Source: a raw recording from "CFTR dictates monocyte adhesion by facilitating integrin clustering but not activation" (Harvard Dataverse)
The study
The authors ask how the chloride channel CFTR, mutated in cystic fibrosis, bears on monocyte adhesion and integrins. In this assay monocytes are filmed in a flow chamber with or without the chemokine CCL2 and with 0, 10 or 50 uM CFTR inhibitor.

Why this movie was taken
It is one of many fields recorded to compare these conditions on three days, not chosen for what it shows. Here CCL2 is present and cells were treated with 50 uM inhibitor (compound and timing not recorded); no addition during the movie is recorded. Cell source is not recorded for this assay; other folders use human blood monocytes. The paper describes a P-selectin and ICAM-1 coating. Greyscale is transmitted light with DIC-like relief; nothing is labelled, so integrins cannot be seen. Dark bands at top and bottom appear to be channel walls. Flow is right to left (inferred from motion); shear stress and time since perfusion began are unknown. 512 x 512 px, about 0.97 um per pixel (inferred); 30 raw frames, 0.1 s apart (inferred), 0 to 2.9 s, without registration or shading correction. 'Adherence' names the assay, not each cell's behaviour. Cell density differs between fields.

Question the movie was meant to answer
How do individual monocytes behave on the coated surface under flow in this condition, and which, if any, change position over about 3 s?

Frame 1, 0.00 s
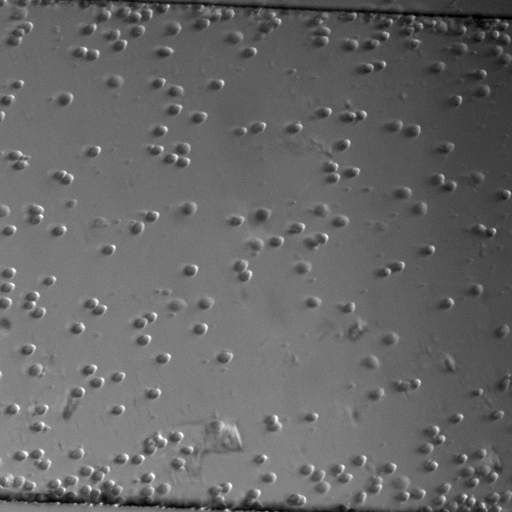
Monocytes leave the blood by being caught on the vessel wall, and this chamber reproduces that step with a coating reported in the paper as P-selectin and ICAM-1. In other work, P-selectin binds PSGL-1 on the monocyte through fast-forming, short-lived bonds that let the cell roll. CCL2 then signals through CCR2 to activate and cluster β2 integrins such as LFA-1, which grip ICAM-1 and stop the cell against the drag of flow. Related work reports that monocytes lacking CFTR activate these integrins normally but fail to cluster them, and so adhere poorly (PMC13685610). Here CCL2 is present and the cells were treated with 50 µM CFTR inhibitor, so weaker arrest would fit a role for CFTR, but only by comparison with other fields.

At this moment many cells lie at or near the coated surface, singly or in pairs and small clumps, and more densely along the channel walls. Most are compact and round to slightly oval, about 12-13 µm across, with no obvious broad spreading, so they probably have not flattened onto ICAM-1. Sharply outlined cells share a focal plane, presumably the coated floor. A minority are somewhat larger and soft-edged; they may be flatter cells on the floor or cells out of focus, and one frame cannot say which. Nor can it separate arrested cells from rolling, settled or drifting ones; displacement over the next 3 s will help.

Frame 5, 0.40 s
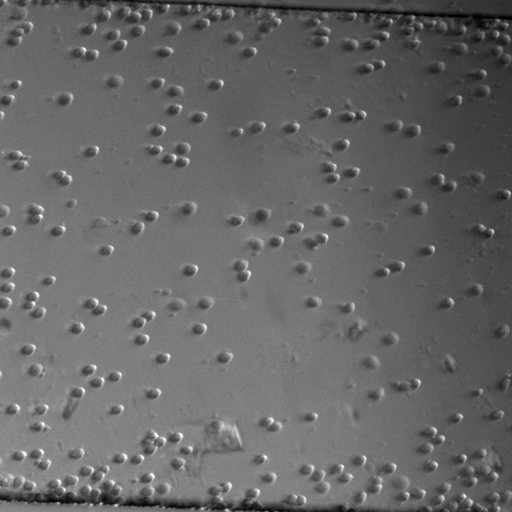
The monocytes now separate by how firmly the surface holds them. Most stay put over 0.4 s, as expected for arrested cells, though this is too short to prove arrest. A scattered minority creep downstream by about 2-3.5 µm (roughly 5-9 µm/s), and others by about 1 µm, while neighbours stay fixed, which rules out stage drift. That slow, continuous travel fits rolling on P-selectin bonds that break behind and reform in front; sliding without bonds is possible if shear is very low.

In one doublet near the lower wall, the upper cell swings about 5 µm downstream while its partner barely moves, so the pair pivots, probably around the better-anchored cell.

The larger, soft-edged cells do not move measurably. Cells suspended in the flow should have been swept along, so these must be held on some surface: flattened on the coating or, if out of focus, stuck to the opposite wall. Firm holding evidently persists in many inhibitor-treated cells, but this field alone cannot show whether it is weakened.

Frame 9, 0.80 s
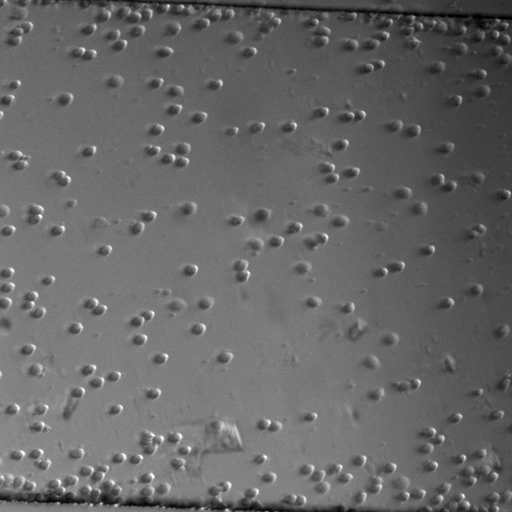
Monocytes keep sorting into held and slowly yielding cells. Many sharply focused ones, single and paired, move another 1-3 µm downstream (about 3-7 µm/s), so creeping is widespread. The larger, soft-edged cells stay fixed, as do some sharp ones. A small single cell in mid-channel goes faster, about 5 µm (roughly 12 µm/s). This spread of speeds would fit differing numbers of P-selectin and integrin bonds, though varying drag could contribute.

Cell-cell contacts shape the motion too. In a pair at the far upstream side, the surface bonds of one cell give way: between 0.6 and 0.8 s this sharper cell swings roughly 15 µm around its partner, from the upstream to the downstream side, mostly within 0.1 s. The partner does not move, so it is the anchor, and the contact between the two probably kept the loosened cell from being carried off. The doublet near the lower wall pivots in the same way but slowly, its upper cell advancing about 3 µm around a nearly stationary partner.

In a clump near the lower wall, a monocyte bearing a beaded aggregate leans further downstream over a stationary neighbour. The beads may be platelets, fragments or blebs.

No creeping cell clearly makes a lasting stop, so integrin-driven arrest is not seen happening here.

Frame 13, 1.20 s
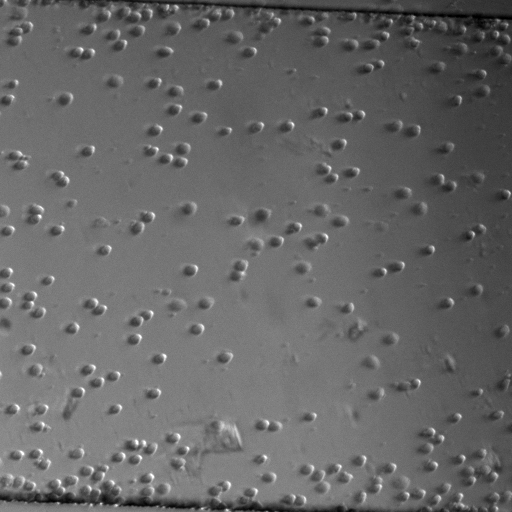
Tethers now give way in sudden slips, not only by steady creep. In the clump near the lower wall, the monocyte with its beaded aggregate swings from above its neighbour to that cell's downstream side, its leading edge covering about 12 µm in 0.2 s (roughly 60 µm/s) and then slowing sharply. The smooth cell body, which trailed the beads, now appears to lead, so the unit has probably flipped end over end. The neighbour advances only about 1 µm, so it is probably the anchor that keeps the others from being swept away. Rupture of surface bonds followed by restraint through cell-cell contact or new bonds would fit. In other work L-selectin binding PSGL-1 links monocytes to already adherent leukocytes (PMC6527602), but nothing here identifies the link.

In a mid-channel doublet, the lower cell creeps about 2-3 µm around its fixed partner over the first second, then jumps about 3 µm downstream between 1.1 and 1.2 s. The small single cell also moves in steps: it slips about 4 µm within 0.1 s, then slows to about 3 µm/s by 1.2 s. In neutrophils on P-selectin, breakage of one load-bearing tether gives such forward microjumps (PMC4928115).

Free flow is far faster. A faint streak, probably an unbound cell, crosses the field in two frames at about 2.4 mm/s without being caught. Many cells remain fixed, so local bonding probably matters, but these frames cannot attribute that to CFTR inhibition.

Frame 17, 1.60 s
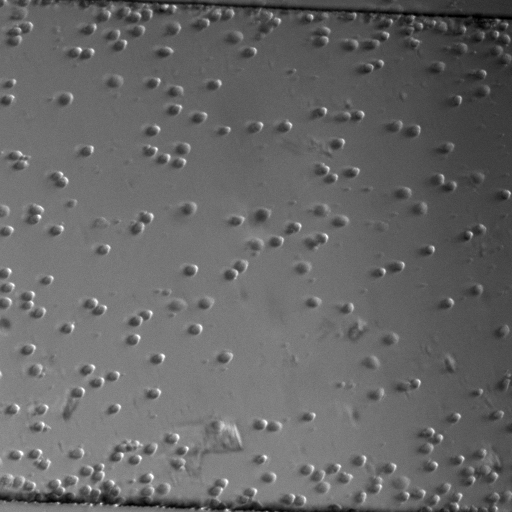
Slips are still mostly being caught, and one monocyte changes anchors as it goes. In the lower clump, the monocyte with the beaded aggregate stretches downstream into a chain. By 1.5-1.6 s its smooth leading cell overlaps or touches a second, stationary monocyte while its beaded tail is just drawing clear of the first. One adherent cell thus seems to take over from another as the restraint, although bonds to the coating could also be braking it.

In the mid-channel doublet, the lower cell moves about 4 µm in the first 0.1 s, then only about 2 µm over the next 0.3 s while its partner stays put. The cell has swung toward the partner's downstream side, so the cell-cell contact may now bear more of the drag, although new bonds to the coating could brake it too.

A single cell nearer the lower wall travels about 5 µm, roughly half of it between 1.3 and 1.4 s. With no neighbour to hold it, this uneven motion fits stepwise breakage and re-formation of surface bonds, probably P-selectin with PSGL-1. Other cells creep 1-3 µm, and many stay fixed.

One hold is starting to fail: at 1.6 s the downstream cell of an upper mid-channel pair smears downstream after creeping steadily, so its remaining bonds are probably giving way.

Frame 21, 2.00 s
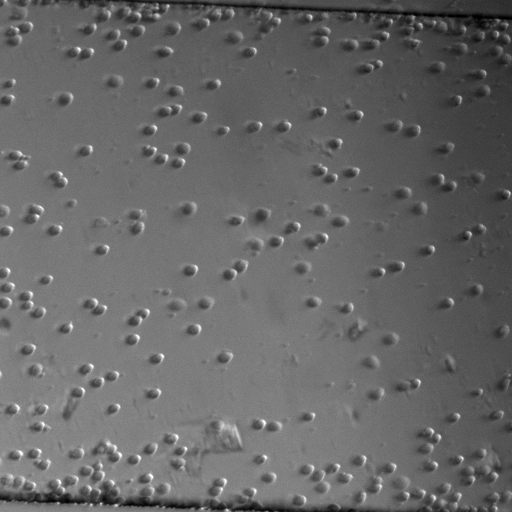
Detachment and recapture now join rolling and slipping. In an upper mid-channel pair, the downstream cell's last bonds fail together at 1.6-1.7 s while its partner stays. It leaves a streak along its flow lane, at least 1.2 mm/s, that runs almost to a fixed monocyte about 170 µm downstream, where a new cell is blurred at 1.8 s and sharp at 1.9 s. It is therefore almost certainly the same cell. Halting beside an adherent monocyte fits secondary capture, which in other work depends on L-selectin binding PSGL-1 (PMC6527602); new bonds to the coating may help hold it.

The lower clump repeats the principle at short range. The monocyte with the beaded aggregate has left its first anchor and now pivots on the second, the beads whipping over the top from the upstream to the downstream side between 1.7 and 2.0 s. Neither the anchor nor the clump's link to it gives way.

Other links hold through large slips. In a doublet farther downstream, the upper cell swings about 9 µm past its partner, mostly after 1.9 s.

Near the lower wall, one member of another pair is torn off between 1.9 and 2.0 s, leaving a short streak directed downstream along the wall. Most cells remain held or creep slowly.

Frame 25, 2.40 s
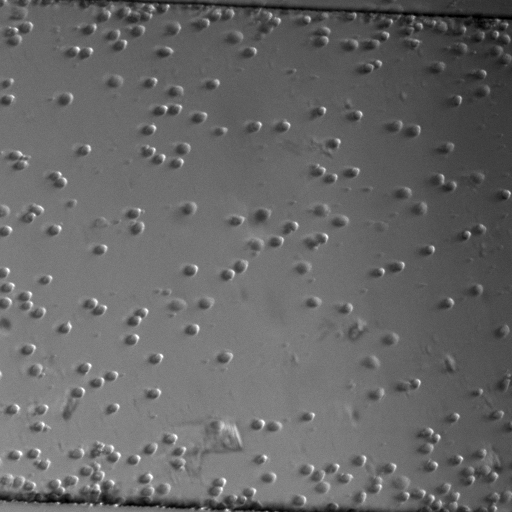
Recapture proves repeatable, but it is not the same as arrest. The wall-side cell torn off by 2.0 s has lodged by 2.1 s against another cell about 55 µm downstream, a second catch beside an already held neighbour. Also at the lower wall, one cell of a cluster lets go at about 2.2 s and a new body lodges on cells roughly 20 µm downstream by 2.4 s, probably the same cell. No monocyte in open mid-channel is clearly torn away.

The cell caught earlier in the upper channel slides on. It moves about 5 µm, most of it between 2.1 and 2.2 s, while the monocyte that stopped it does not move. The two pull from overlapping outlines to barely touching, yet the leading cell is not swept off. Its own surface bonds therefore probably now hold it, perhaps helped by a thin membrane tether too fine to resolve here.

In a doublet farther downstream, the lower cell swings about 4 µm around a fixed partner. In the lower clump, the beaded aggregate settles downstream of its second anchor, shifting only a few µm.

Many single cells creep 1-3 µm, fitting repeated turnover of a few selectin or weak integrin bonds, while others stay fixed. Firm holding and incomplete arrest still coexist in this inhibitor-treated field, so CFTR's contribution cannot be judged from it alone.

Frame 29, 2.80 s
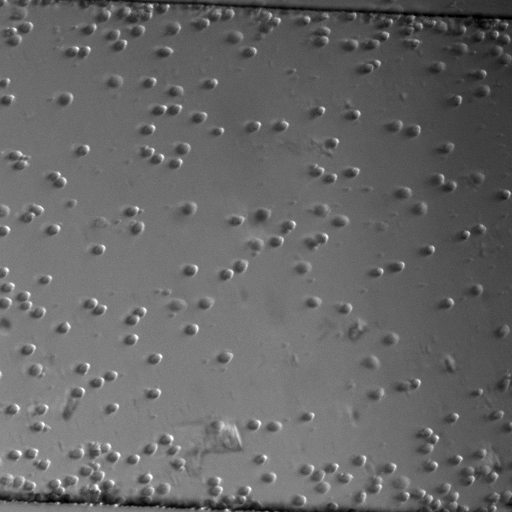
The monocytes keep yielding a few bonds at a time rather than failing outright, and no cell in open mid-channel clearly detaches over this interval. The largest moves are near the lower wall: one cell glides about 6 µm downstream from beside its neighbour (about 15 µm/s), and another travels about 4 µm. The first advances in every frame, fitting rapid P-selectin bond turnover better than one abrupt rupture.

Paired cells show local anchorage again. By the wall, the upper cell of a doublet swings about 5 µm over an almost fixed partner; nearby, a downstream cell separates about 4 µm from a stationary neighbour without being swept off, so it probably has its own surface bonds. The beaded aggregate shifts with an adjoining cell by about 3 µm.

Many other sharp cells creep 1-3 µm, while the larger, blurred cells remain fixed. After 2.8 s, firm holding and incomplete arrest coexist; only comparison with uninhibited fields can test CFTR's part.

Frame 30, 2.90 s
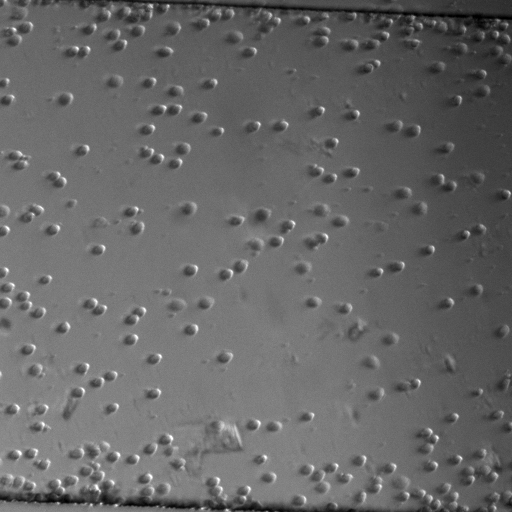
The last bonds of one monocyte near the lower wall are probably loosening. It slips about 4 µm downstream in 0.1 s (roughly 40 µm/s) past nearly fixed neighbours and loses its sharp outline. That would fit a cell lifting or tipping off the coating as surface bonds fail, although motion blur could contribute. It is still in view, and the recording ends before showing whether it is swept off or caught again.

Recapture at the wall also proves temporary. The cell that lodged there at 2.1 s was already blurring at 2.8 s and has now left its place; a blurred body several µm downstream is probably the same cell. It stayed only about 0.7 s, so the hold had not become firm arrest.

In the clump with the beaded aggregate, the beads and their adjoining cell shift only about 1-2 µm but also blur, so they probably swing about their attachment without breaking free.

Elsewhere, most cells move less than about 1 µm, too little over 0.1 s to separate slow rolling from arrest. Across the 2.9 s, this inhibitor-treated population ranges from firmly held through creeping and pivoting to occasional detachment; which molecules set those differences, and whether CFTR inhibition shifts the balance, remains untested here.

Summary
Monocytes leave the blood by rolling on selectins, then arresting when chemokine-activated, clustered integrins grip ICAM-1. Here CCL2 was present and the cells had been treated with 50 µM CFTR inhibitor. Over 2.9 s the cells show a wide range of holding strength. Many, including the large soft-edged ones, never move. Others creep downstream throughout, averaging about 1-6 µm/s with brief faster slips, as expected if a few bonds keep breaking and re-forming.

In pairs, a loosened cell pivots around a better-held partner: gradually near the lower wall, or by a sudden slip at the far upstream side at 0.6-0.8 s and in mid-channel at 1.1-1.3 s. One upper mid-channel cell detaches at 1.6-1.7 s, streaks downstream and halts beside a fixed monocyte about 170 µm away by 1.9 s. A wall-side cell torn off by 2.0 s lodges about 55 µm downstream by 2.1 s but has left that place by 2.9 s. A monocyte carrying a beaded aggregate travels roughly 55 µm near the lower wall, pivoting first over one adherent cell and then over another; a similar beaded clump moves a comparable distance along the upper wall. No creeping cell clearly arrests for good.

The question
Partly answered. Individual behaviour is clear: comparing 0.00 with 2.90 s, many single monocytes shift less than about 1 µm, while many sharply focused ones move about 5-15 µm and a small mid-channel cell about 22 µm, slowing at 1.2-2.3 s and then speeding up again. Pivoting shows in the upstream pair (0.60, 0.90 s), the lower-wall doublet (0.00, 0.80 s) and the mid-channel doublet (0.80, 1.60 s). Detachment and recapture show between 1.60 and 2.10 s. Three seconds cannot prove stable arrest, and unlabelled cells cannot reveal which bonds hold them.

Sister fields show why one field cannot judge CFTR. About 29% of tracked objects here move more than 2.6 µm, against 74% in another field of the same condition, 70-74% in two fields without CCL2 or inhibitor, and 3% in one CCL2 field with 10 µM inhibitor. Weaker arrest at 50 than at 10 µM would fit a role for CFTR, but the spread within one condition is large, cell density differs and the counts include some debris. No CCL2 field without inhibitor was compared.

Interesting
First, the beaded monocyte passes from one adherent cell to the next. Adherent monocytes may hand on cargo, possibly platelets. The movement is clear; molecular contact and bead identity are uncertain. Faster imaging with a platelet label (CD41), and blocking P-selectin, L-selectin or PSGL-1, would test this.

Second, two torn-off cells halted beside already held cells. Secondary capture of monocytes through L-selectin and PSGL-1 is known (PMC6527602), but both cells later moved on, so capture did not secure firm arrest. The lower-wall doublet's moving cell likewise separates by about 8 µm by 2.90 s without being swept off. Own surface bonds or a membrane tether could restrain it; membrane dye at higher magnification, with ICAM-1-only and P-selectin-only coatings, could distinguish these.

Third, creeping is several hundredfold slower than the free flight of the detached cell, at least 1.2 mm/s, and of an unbound streak at about 2.4 mm/s. This favours bond-limited rolling over unbonded sliding, with good confidence about the speeds. Measured shear, uncoated controls and EDTA or blocking antibodies would test the cause.

